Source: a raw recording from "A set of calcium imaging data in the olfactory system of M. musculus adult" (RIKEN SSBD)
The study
The authors use in vivo two-photon GCaMP imaging at several levels of the adult mouse olfactory system, comparing activity during nasal airflow and during odors at several dilutions.

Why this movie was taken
It is one trial of a concentration series that also includes butyric acid dilutions and a no-odor blank. The mouse is tracheotomized, with artificial sniffing, one cycle per 0.6 s (inferred). GCaMP3 reports calcium in olfactory bulb mitral/tufted cells, probably their dendrites in glomeruli (inferred). The odor is 'Hex' (hexanoic acid or hexanal) 1:300, read from the file label. Stimulus times are not recorded; onset near 55 s is inferred from sampled trials of the series, and offset is unknown. Both panels show the same 509 x 24 µm strip. Top: gray fluorescence. Bottom: dF/F against the 48-53 s mean (black no change; red, yellow, white increases; blue, cyan decreases). The 207 frames, each the mean of 3 scans, are 0.106 s apart and cover 48.0-69.8 s of a 73 s recording. The dF/F is blurred; motion and bleaching are uncorrected and no breathing trace is supplied.

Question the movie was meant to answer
Does mitral/tufted fluorescence change around odor presentation, and if so where along the strip, when, in which direction, and with any relation to the sniff cycle?

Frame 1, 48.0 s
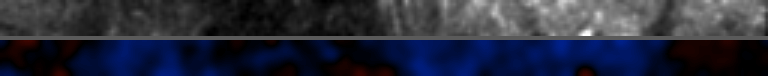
Mitral and tufted cells, the output neurons of the olfactory bulb, are probably being filmed here through their apical dendrites. In each glomerulus, dendritic tufts receive glutamate from olfactory sensory neurons that share one odorant receptor, while periglomerular and short-axon cells shape that input through inhibition. Excitation opens calcium channels and NMDA receptors, so GCaMP3 brightens; inhibition of ongoing firing can dim it. Sensory neurons also respond to airflow itself, in other work partly through mechanosensitivity, so the artificial sniff can pace the bulb even without odor. The trial asks what hexanal or hexanoic acid adds to that rhythm, and in which glomeruli.

The network is now in its pre-odor state, presumably receiving only sniffed air. Resting fluorescence is uneven: one half of the strip holds bright, finely textured neuropil, probably dense labelled dendrites, next to a dim stretch. That stretch probably holds fewer labelled dendrites, or dendrites with low resting calcium, rather than lying under a vessel, because butyric acid brightens it strongly in other trials of this series. Calcium sits slightly below its baseline mean along most of the strip, with small patches slightly above, mainly near the two ends. No glomerulus-sized domain is strongly active. A shared shallow dip could be a trough between sniffs, but slow drift or slight brain movement would look the same in one frame.

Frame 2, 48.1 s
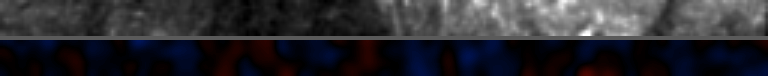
The mitral and tufted cells remain in their pre-odor state, and the shallow dip shared along most of the strip is already lifting. Within about 0.1 s, signal in the brightest neuropil returned from about 8% below baseline to baseline, and the moderately labelled block and the neuropil beside the dim stretch recovered most of the way, while the end region slipped from slightly above to slightly below. What remains is a scatter of weak increases and decreases, with no glomerulus-sized domain standing out.

A sniff-driven rise in dendritic calcium could begin this quickly, because GCaMP3 starts to brighten within tens of milliseconds of calcium entry. The labelled domains change most and the dim stretch hardly at all, without a measurable sideways shift of the tissue, so a calcium rise is more likely than movement, although a slight focus change could still add to it. The opposite change in the end region may mean that it follows the sniff at a different phase. One such swing cannot establish a sniff rhythm: that would need the same dendrites to rise and fall about every 0.6 s, or roughly every six frames.

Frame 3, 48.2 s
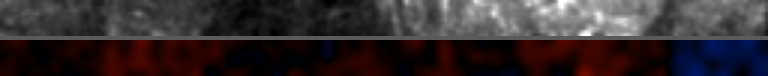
The mitral and tufted cell dendrites are still in the pre-odor state, but the strip now splits into two parts. Calcium signal sits about 6% above baseline in the brightest neuropil and the moderately labelled block, while the end region beyond that neuropil falls about 6% below it. This decline began in the previous frame, and its edge follows the dark gap between the two labelled areas, so the end region could be a separate glomerulus.

Glomeruli can peak at different sniff phases in other work, because their sensory input differs in strength and delay and local inhibition can arrive later. Mitral and tufted cells can even show phasic suppression linked to inhaling clean air (PMC6597857). One glomerulus could therefore be losing calcium as its neighbours gain it, all within airflow-driven activity. Sideways movement is an unlikely cause, since the fine texture of the end region stays in place to within about 0.3 µm while the whole domain dims. The opposition would still have to recur at the sniff interval to count as a rhythm.

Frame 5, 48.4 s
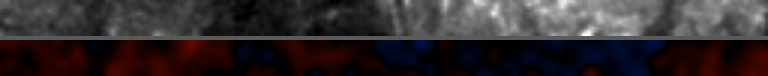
The mitral and tufted cell dendrites, still without odor, have reversed the earlier contrast: the end region returns from below baseline to slightly above it, while the brightly labelled neuropil slips slightly below. The end region stayed low at 48.3 s before recovering in one frame, and the neuropil faded more gradually. At the opposite end, the moderately labelled tissue between a dark band and the dim stretch rose almost as one block at 48.3 s, to about 10% above baseline, then partly relaxed.

The block is about 65 µm wide, and its edges match the resting label, as a glomerulus sharing one sensory input might look, so a weak airflow-driven rise there is probable. Its quick partial loss does not argue against calcium: after strong butyric acid responses in other trials, the indicator in this same block loses about half its signal in 0.2-0.3 s, and GCaMP3 decay in heart muscle cells takes about 0.2 s (PMC4630588). The end region changes sign as a whole domain with its texture in place, which also fits calcium better than sideways movement. Less than one sniff cycle has passed, so the reversal does not yet show sniff locking.

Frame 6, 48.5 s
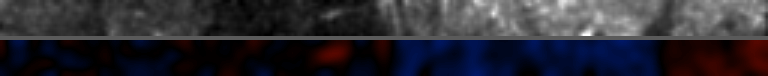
The mitral and tufted dendrites in the brightly labelled neuropil are losing signal together, still before odor. They were slightly above baseline at 48.2 s, a little below at 48.4 s, and now dim almost as one block up to the dark gap, beyond which the end region rises further. This stepwise decline over about 0.3 s fits calcium clearance after a weak airflow-driven input, perhaps with local inhibition.

About 0.5 s after the first frame's dip, most of the neuropil is low and the end region relatively high again, close to one sniff interval. That is a first hint of sniff pacing, with the end region out of phase, but one repeat is not a rhythm. The moderately labelled block is back near baseline after its rise at 48.3 s, a rise and fall that fits within one sniff and within the speed of GCaMP3. A small increase in the dim stretch overlies a thin process that looks sharper; it could be a brief local calcium rise in that process or a slight change of focus.

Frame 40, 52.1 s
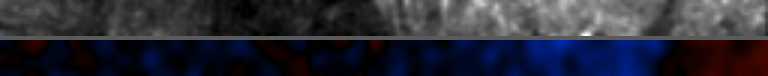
The mitral and tufted dendrites are still in their pre-odor state, with no lasting rise in any presumed glomerulus, but sniff pacing is now clear. Through about seven cycles since the start, the block, the neuropil and the end region have each swung by roughly 5% either side of baseline every 0.60 s. The arrangement seen at 48.5 s, low calcium signal in the brightly labelled neuropil and raised signal in the end region, is back 3.6 s later, six sniffs on. Within the latest cycle the moderately labelled block and the near edge of the neuropil rise by 51.8-51.9 s while the end region is low or recovering; the end region then rises as the rest of the neuropil falls.

The brightest neuropil leads the block by just under 0.1 s and the end region follows it by about 0.2 s. Airflow-driven input reaching glomeruli at different delays, shaped by local inhibition, could produce this staggered order. The same order appears in the blank trial, so it needs no odor. The swing keeps one phase within each domain and steps abruptly at its border, with under about 0.1 µm of sideways movement at the sniff rate, so lateral brain movement is an unlikely source.

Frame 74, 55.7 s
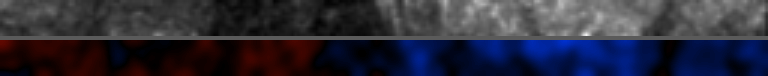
The mitral and tufted dendrites of the end region have just lost their sniff-paced rise, soon after the inferred odor onset near 55 s. They peaked above baseline every sniff up to 55.1 s; at the next expected peak, 55.7 s, they stay about 6% below. The brightest neuropil has also stayed 6-11% below baseline from about 55.1 s through a whole sniff cycle, while the dim stretch is slightly raised. The neuropil nearer the dim stretch, raised at 53.7-54.2 s, now also stays mostly low.

Early odor-driven inhibition of ongoing firing is the likeliest cause, from periglomerular, short-axon or granule cells recruited by glomeruli that the odor excites, perhaps outside this strip. The blank trial shows no such drop at this time, and bleaching would be gradual rather than stepwise; a small focus change remains possible. No strong glomerular excitation accompanies it, although butyric acid excites the block strongly within a sniff of onset in other trials, so the block's receptor is probably insensitive to this odor.

Sniff pacing continues in the moderately labelled block, which rises from 55.3 s, peaks near 55.5 s and falls back by 55.7 s. Suppression has therefore not simply cut airflow-driven input everywhere.

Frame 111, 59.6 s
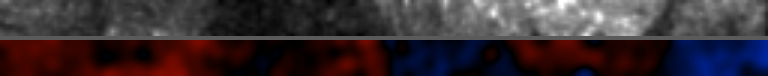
The mitral and tufted dendrites still show no strong odor-driven excitation about 4.5 s after the inferred onset; instead, suppression has settled into particular glomeruli. The end region has stayed about 10% below baseline since 56 s, and its sniff-paced swing has shrunk to roughly a fifth of its earlier size, as sustained suppression of ongoing firing by periglomerular, short-axon or granule cell inhibition would look. The neuropil nearer the dim stretch also stays mostly low, around 6% below, but keeps rising with each sniff. The brightest neuropil has recovered and swings around baseline, so its early suppression was brief, and its recovery argues against bleaching as the main cause there. The dim stretch remains slightly raised, most clearly at its border with the suppressed neuropil.

Sniff pacing persists: the moderately labelled block falls by 59.3-59.4 s and rises again by 59.6 s, with the brightest neuropil recovering about 0.1 s earlier. Their similar phase fits shared airflow input with different delays. The end region dims as one domain up to the dark gap, with no sharpening of its texture and little movement, and it dims with butyric acid too but not in the blank. That favors odor-linked inhibition, although a slow focus change cannot be fully excluded.

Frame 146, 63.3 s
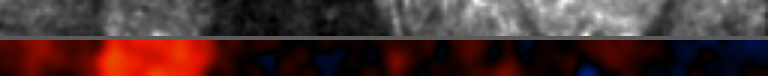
The mitral and tufted dendrites of three presumed glomeruli have been excited in turn since about 61 s, the strongest excitation so far. The tissue at the far end beside the moderately labelled block climbs first, to about 28% above baseline at 61.5 s. The brightest neuropil, which had been near baseline, jumps to about 36% at 61.9-62.0 s and fades over the next two sniffs. The block, already larger at 60.8 s, climbs over successive sniffs and peaks near 63.2 s at about 35%, staying above baseline between sniffs. Each rise stops at the domain's resting borders while the puncta stay in place, so a focus shift is a weak explanation.

Strong butyric acid responses in other trials collapse from about 61.2 s, so if valve timing is shared, odor ends near 61 s and these bursts are probably responses to offset. Release from inhibition, rebound firing or renewed sensory input could each drive them. The far-end tissue also rises then with butyric acid, whereas the blank shows no such burst. In other work some juxtaglomerular neurons fire at odor offset (PMC3578271).

Suppression outlasts this excitation elsewhere. The neuropil nearer the dim stretch stays below baseline until a sniff peak at 63.1-63.3 s, and the end region lightens in part from 62.7 s.

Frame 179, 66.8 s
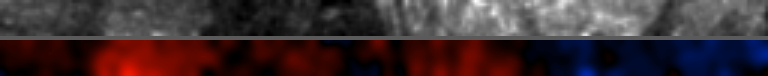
The mitral and tufted dendrites have largely returned to their airflow-paced state. In the moderately labelled block, excitation persisted through another sniff peak of about 30% at 63.9 s, then waned; now calcium signal falls to baseline at 66.5-66.6 s and climbs to a peak of about 16%, less than half of the one about six sniffs earlier. Excitatory drive has probably faded with the end of the presumed offset response, so calcium clears between sniffs and airflow-paced input remains.

The neuropil nearer the dim stretch has come out of suppression. Its sniff swing never stopped, but it now rides around and above baseline, reaching about 12% at 66.2 s, is near baseline mid-cycle and raised again by 66.7 s. Rebound after inhibition could lift it, or a spontaneous fluctuation of the size seen in the blank. The brightest neuropil stays mostly low.

The end region kept small sniff peaks below baseline until about 64.5 s, and from about 65.1 s its peaks reach 4-5% above baseline again. It is now near or above baseline while the block falls, then dims as the block rises, as it did before odor. Recovery of the original phase and swing suggests that the inhibition there has ended rather than that the dendrites were damaged or the label bleached.

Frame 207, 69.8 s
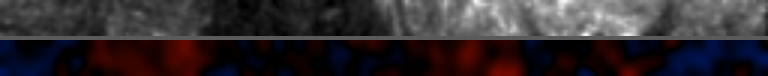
The mitral and tufted dendrites end the trial paced by sniffing, with no odor-driven excitation left in any presumed glomerulus. Calcium signal in the moderately labelled block falls from slightly above baseline at 69.3 s to below it at 69.5-69.6 s, then rises modestly by 69.8 s, about five sniffs after its stronger rise at 66.8 s. Extra excitatory drive has probably gone, though bleaching could also lower the trough.

The brightest neuropil is lowest at 69.4-69.5 s and recovers about 0.1 s before the block, as it did near 59.5 s, which suits shared airflow input with different delays. The end region does the opposite, raised at 69.4-69.5 s and low by 69.7-69.8 s. Its swing and phase match those before odor, so the long suppression was temporary and the underlying sniff-driven input is intact.

The tissue moves sideways by well under 1 µm within this cycle, and the blank trial shows the same phase order with each domain swinging as a unit, so movement is unlikely to make this rhythm. The blank lacks both the end region's long dimming and the strong bursts after 61 s, which makes these the best candidates for odor-linked responses.

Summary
Each olfactory bulb glomerulus receives sensory neurons sharing one receptor. Their glutamate excites mitral and tufted dendrites, while local interneurons inhibit the circuit, and sniffed air can drive it even without odor. Before odor, GCaMP3 calcium swung weakly, about 5% either side of baseline every 0.60 s, with the brightest neuropil just ahead of the moderately labelled block and the end region about 0.2 s behind it. At about 55.3 s the end region fell below baseline; it stayed about 10% down from 56 to 62.6 s, with its sniff swing shrunk to about a fifth. It lightened in part from 62.7 s, and rises above baseline returned by about 65 s. The neuropil nearer the dim stretch was also suppressed, from about 55 to 63 s, and the brightest neuropil only briefly, until about 57 s. From about 61 s came the strongest excitation: far-end tissue beside the block (61.5 s, about 28%), the brightest neuropil (62.0 s, about 36%), then the block (63.2 s, about 35%). All returned to weak, sniff-paced swings by the end.

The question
Mostly answered for this trial. Fluorescence decreases near the inferred onset in the end region and the neuropil, and increases from about 61 s in the far-end tissue, brightest neuropil and block. The blank trial shows neither the end region's dimming nor the bursts of far-end tissue and brightest neuropil near 61-62 s. Its block drifts upward too, but with sniff peaks up to about 17% rather than 35%. Butyric acid also dims the end region, and its strong excitation of the block collapses from about 61.2 s, so odor probably ends near 61 s and the late rises are probably offset-linked. The sniff relation is supported by the fixed 0.60 s period and the same phase order in the blank; without a breathing trace the absolute phase is unknown. Sideways movement is too small and the swings too uniform within each domain to explain the rhythm; slow focus change is not fully excluded. One trial and one blank do not give reliability.

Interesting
1. The same glomeruli can be driven in opposite directions by different odors. The neuropil nearer the dim stretch is suppressed here but strongly excited by butyric acid, while the end region is suppressed by both after a brief rise at higher butyric acid concentrations. Inhibition from periglomerular, short-axon or granule cells, recruited by other active glomeruli, could lower ongoing firing; in other work, stronger excitation goes with stronger suppression in subsets of glomeruli (PMC11908152). Confidence is moderate to high for suppression, lower for its source. Repeated trials with a calcium-independent red label would test it; blocking GABA receptors should reduce the dimming if GABA causes it.

2. Excitation after about 61 s appears in three domains in sequence, while the end region is still suppressed. It could be an offset response, rebound from inhibition, or late recruitment; some juxtaglomerular neurons respond at odor offset (PMC3578271). Confidence is moderate, because offset is inferred from other trials. Recording valve times and varying odor duration would show whether it follows offset.

3. The block and end region swing roughly in opposition within a sniff before and after odor and in the blank, but no longer do so during suppression. Different input delays or lateral inhibition could explain this. Confidence is high for the phase difference, low for its mechanism. Changing sniff rate and stopping nasal airflow while breathing continues through the tracheotomy would separate airflow-driven input from residual movement.

